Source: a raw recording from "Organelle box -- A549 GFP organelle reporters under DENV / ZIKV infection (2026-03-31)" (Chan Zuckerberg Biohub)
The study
Live A549 human lung adenocarcinoma cells, each well carrying one GFP-tagged organelle marker, are imaged in 3D every 6 hours under Dengue virus infection, Zika virus infection or no infection (two replicate wells).

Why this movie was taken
It is one of 9 fields of the dengue well C2 with this marker, part of a systematic collection and not chosen for what it shows; fields of one well may overlap and are not independent replicates. Left panel: GFP-tagged TOMM20 (mitochondrial outer membrane), a maximum projection that may not span the cells' whole depth, gamma 0.7; the brightest parts can saturate. Right panel: label-free phase of the same field, one plane, reconstructed from brightfield. Spinning-disk confocal, 0.352 µm per pixel, so each panel is about 210 µm wide. Only 4 frames, at 0, 6, 12 and 18 h after the first; filming began a few hours after virus was added, exact delay and dose not given. No channel reports which cells are infected. Cells can move, divide or detach unseen between frames. Contrast is fixed; no correction for bleaching, drift or focus was added.

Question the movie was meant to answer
Do the distribution, shape or brightness of the mitochondria, or the cells' number and appearance, change over 18 h in a dengue-infected well, and how does this compare with the uninfected and Zika wells?

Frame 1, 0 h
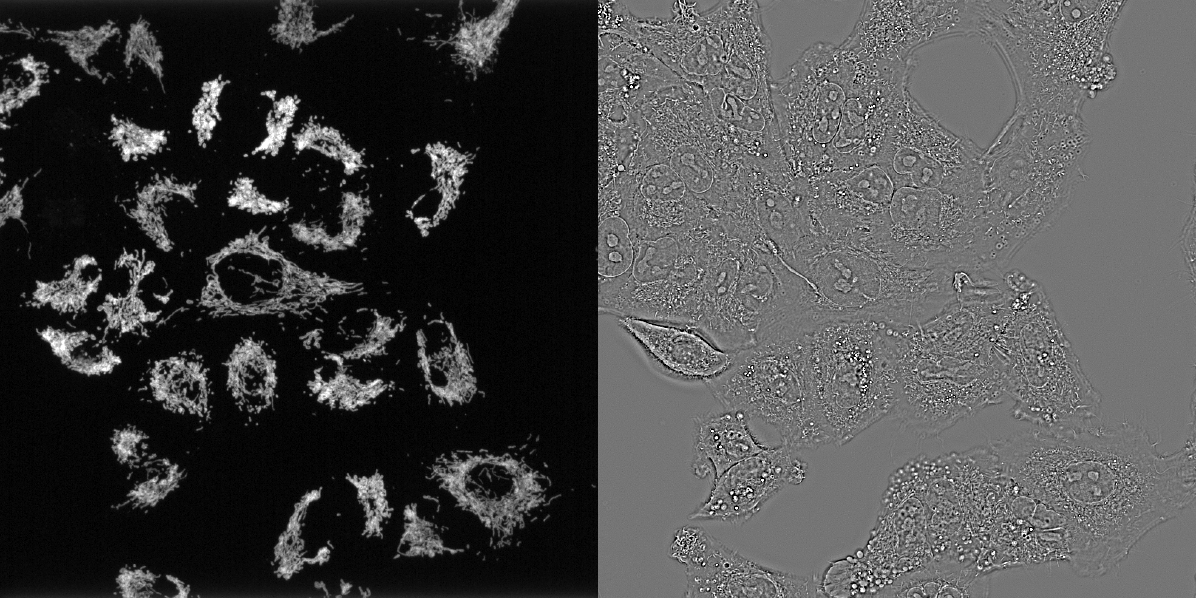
These are A549 lung epithelial cells carrying GFP on TOMM20, an import receptor of the mitochondrial outer membrane, so the signal outlines the mitochondria but does not report their membrane potential or respiration. Fusion by mitofusins and OPA1 and fission by DRP1 set mitochondrial length, while transport, mainly along microtubules, sets their position. Dengue virus replicates on ER membranes, which contact mitochondria, and mitochondria also carry MAVS, the adaptor for RIG-I antiviral signalling. In other work dengue has been reported both to elongate mitochondria by restraining DRP1 and to fragment them by cleaving mitofusins, so either direction is plausible here.

At this first time point, already hours after virus addition, the cells mostly form flat, spread islands with intact nuclei and clear nucleoli, without widespread rounding. Their mitochondria are strikingly uneven: one large cell holds long filaments encircling its nucleus and running into a tapered extension, whereas several neighbours pack short rods and grains into dense, brighter crescents, probably beside the nucleus. Dense packing, as well as reporter level, could raise that brightness. Some cells are full of granules or vesicles, and one is narrow and refractile, perhaps poorly attached. Cell cycle, crowding or stress could explain this variety as well as infection, which no channel reports, so this is a mixed baseline.

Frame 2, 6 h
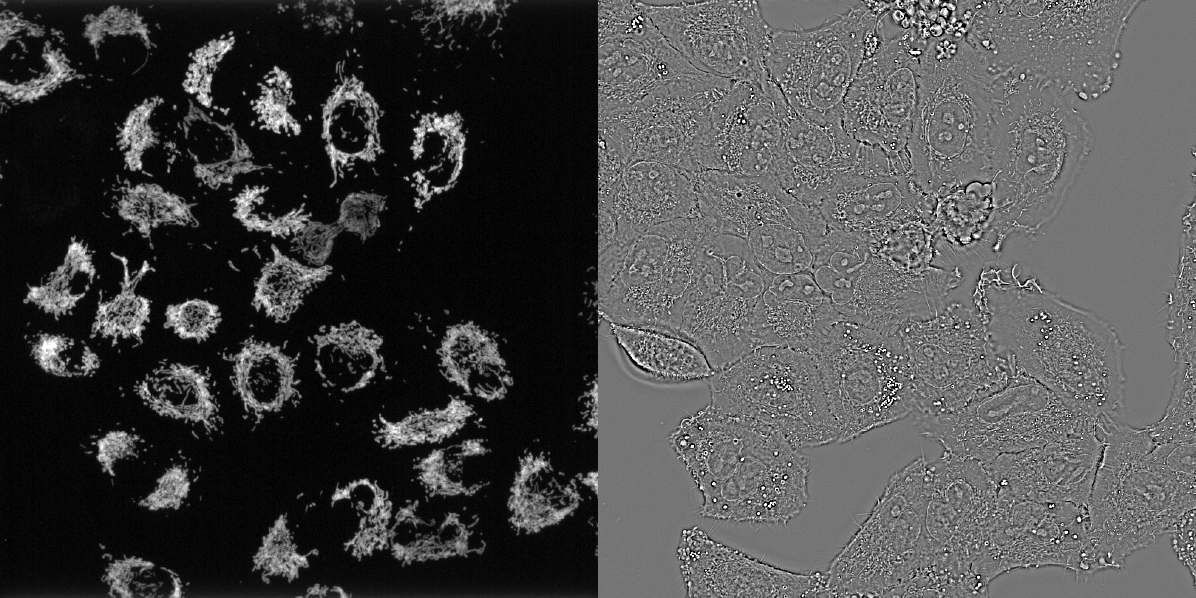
The cells are still proliferating and spreading in this well, so dengue exposure has not shut the population down. Two rounded, rough-surfaced neighbours are joined by a narrow bridge with thin mitochondria running through it, most likely daughters finishing cytokinesis and sharing out the organelle. Their TOMM20 signal is dimmer than their neighbours', perhaps from low reporter expression or because part of the rounded cells lies outside the projected depth. The large filament-rich cell is no longer recognisable nearby; it may be their mother, but six hours is too long to trace it.

Cells have closed the hole in the upper island, and the small granular pair below has flattened out. The narrow refractile cell remains in place, so it is attached after all. At the upper edge, a cluster of large vesicles or blebs suggests one stressed or dying cell.

Mitochondria form fuller perinuclear rings in several cells, yet grains and filaments coexist, with no common shift toward fission or fusion. Spreading alone could open these networks.

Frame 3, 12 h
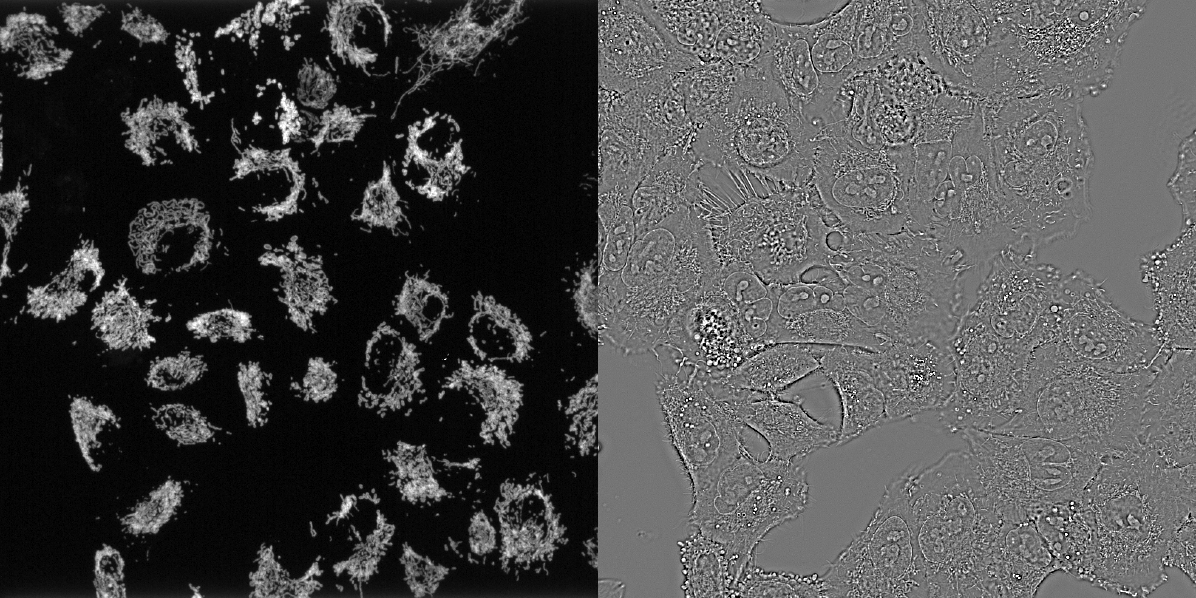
The population keeps growing and rearranging, probably still by division. Near the top, two rounded, rough-surfaced cells lie side by side, both with TOMM20 signal much dimmer than the neighbours' and drawn into fine tubules. They resemble the bridged pair of 6 h, so they are most likely a second division nearing its end, although overlapping cells hide any bridge. An uninfected well shows similar dim, rough pairs. The first pair is no longer recognisable, so its separation went unseen. In the lower island, small compact networks lie where broad rings lay before, as recent divisions would leave, though migration could contribute.

Comb-like strands, probably retraction fibres, span a gap in the upper island, and new openings split the lower one; cells drawing back or rounding to divide could cause both. The narrow refractile cell has gone from its place. A compact, strongly granular body nearby, lying over an attached neighbour's intact network, may be a dying cell. The vesicle cluster at the upper edge is no longer in view.

Beside the rounded pair, another cell carries thick, bright mitochondrial clumps, consistent with fragmentation or swelling, but no thicker or brighter than the densest crescents at 0 h. An edge cell extends long filaments, and many others keep tubular rings. The variety remains cell-by-cell, with infection, stress, crowding and cell-cycle stage all possible causes.

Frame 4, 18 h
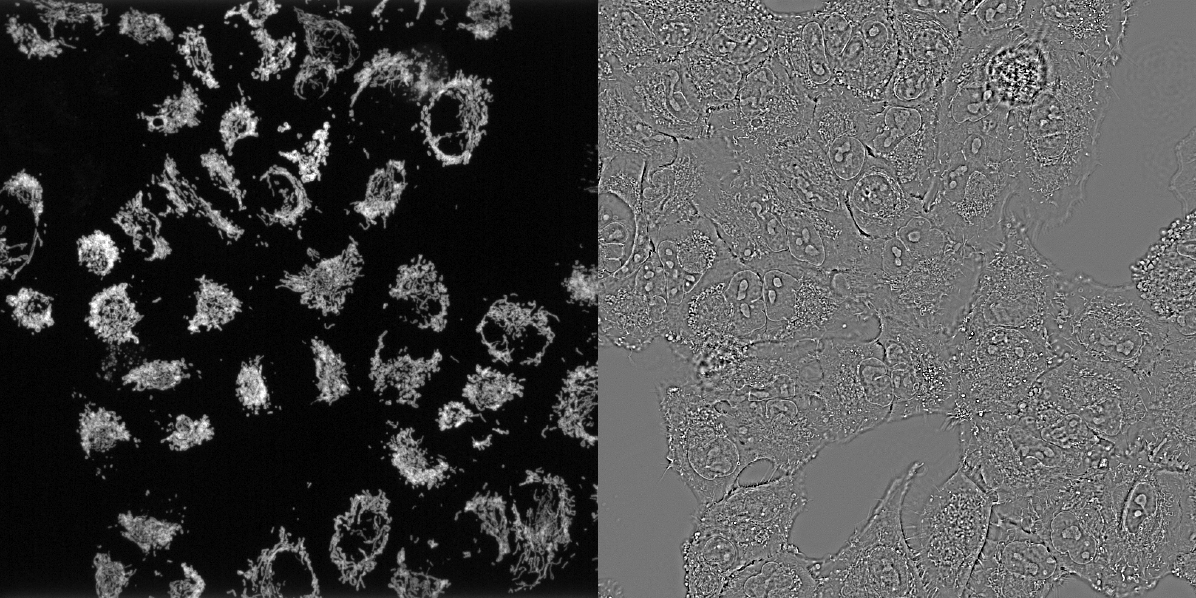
The cells have restored much of the sheet's continuity, so the gaps and openings of 12 h did not lead to general detachment. Neighbours now fill the gap once crossed by probable retraction fibres and the larger opening in the lower island, though a smaller hole persists. Elongated mitochondrial bands within the healed gap suggest that spreading or squeezed cells have drawn their networks out along their length.

Near the top, two adjoining dim cells, each spread flat around its own nucleus, hold loose networks of fine tubules. They are probably the daughters of the rounded pair seen there at 12 h. They remain dim after flattening, which points to low reporter expression more than to rounding.

A rounded, strongly granular cell now lies over flat neighbours near the upper right edge, with blurred TOMM20 signal there, as expected if it has risen partly out of focus. It is probably dying, although a rounded dividing cell is not excluded. The earlier granular body has shrunk to an irregular remnant with faint, scattered TOMM20, supporting death.

One cell keeps very bright mitochondrial clumps, probably the one seen at 12 h, so it has neither died nor visibly recovered. Most neighbours retain short tubules or nuclear rings, with no shared fission or fusion response. Uninfected cells can show similar clumps, so they do not by themselves point to dengue.

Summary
A549 cells continually reshape their mitochondria by fusion, fission and transport along the cytoskeleton, and TOMM20-GFP shows the resulting layout of the outer membrane. At 0 h the cells were mostly spread in islands, with dense crescents of short mitochondria in some cells and long filaments in others. By 6 h they had closed the hole in the upper island, several crescents had opened into rings, and two cells joined by a bridge, most likely late in division, had thin mitochondria running through it. At 12 h a second dim, rounded pair near the top was probably also finishing division, probable retraction fibres crossed a gap, and a cell beside the pair carried thick, bright mitochondrial clumps. By 18 h neighbours had filled most gaps, and two dim, flat cells near the top were probably the second pair's daughters. One earlier granular body was now a shrunken remnant, and another rounded granular cell had appeared, so probable death touched only a few cells. Mitochondrial networks in view rose by eye from about 30 to 45, through division, probably also migration.

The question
Partly. Cell number and coverage increased: cells covered about 74% of the field at 0 h, 87% at 12 h and 88% at 18 h. Isolated cells looked stressed or dying at 6, 12 and 18 h. Mitochondria changed in individual cells, but I saw no common shift toward elongation or fragmentation. Mean brightness over the mitochondria stayed within 5%, and saturation touched under 1% of their area, so projection depth is the larger limit. The densest, brightest packing fell from about 2.5% to 1% of mitochondrial area between 0 and 6 h, as cells spread. The comparison fields behaved alike: coverage rose from 55 to 72% and 55 to 84% in two uninfected fields, 77 to 90% and 75 to 87% in two Zika fields, and 71 to 81% in a second dengue field. Mean brightness again stayed within about 5% in each. An uninfected field also contained a dim, rough, bridged pair and a cell with thick, bright mitochondrial grains. No dengue-specific change is therefore evident in these few fields, but infected cells are not identified, starting densities differ and fields of one well are not independent, so a small effect or one confined to few cells could be missed.

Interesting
1. The cell with clumped mitochondria persists from 12 to 18 h, if it is the same cell. Thick grains could mean fragmentation or swelling, but similar cells occur without virus and the dense crescents at 0 h are as thick and bright. I am confident that clumping alone is not dengue-specific, but not of its cause. Filming every few minutes, then staining for dengue NS3 or double-stranded RNA and for mitochondrial membrane potential, would test it.

2. The dividing pairs at 6 and 12 h and the probable daughters at 18 h are dim with fine tubules, whereas many bright cells have dense clusters. Rounding may dim the projection, but the 18 h cells stay dim when flat, so low reporter level probably contributes. High TOMM20-GFP might itself promote clustering, or packing might simply raise brightness. Confidence is low. Comparing sorted low and high expressers with untagged cells stained for another mitochondrial protein would separate these.

3. The gap spanned by strands at 12 h was filled by 18 h, with elongated mitochondrial bands within it. Cell stretching may align mitochondria. The closure is clear, but the link is tentative. Faster imaging with labelled microtubules, plus mild contractility inhibition, would test it.

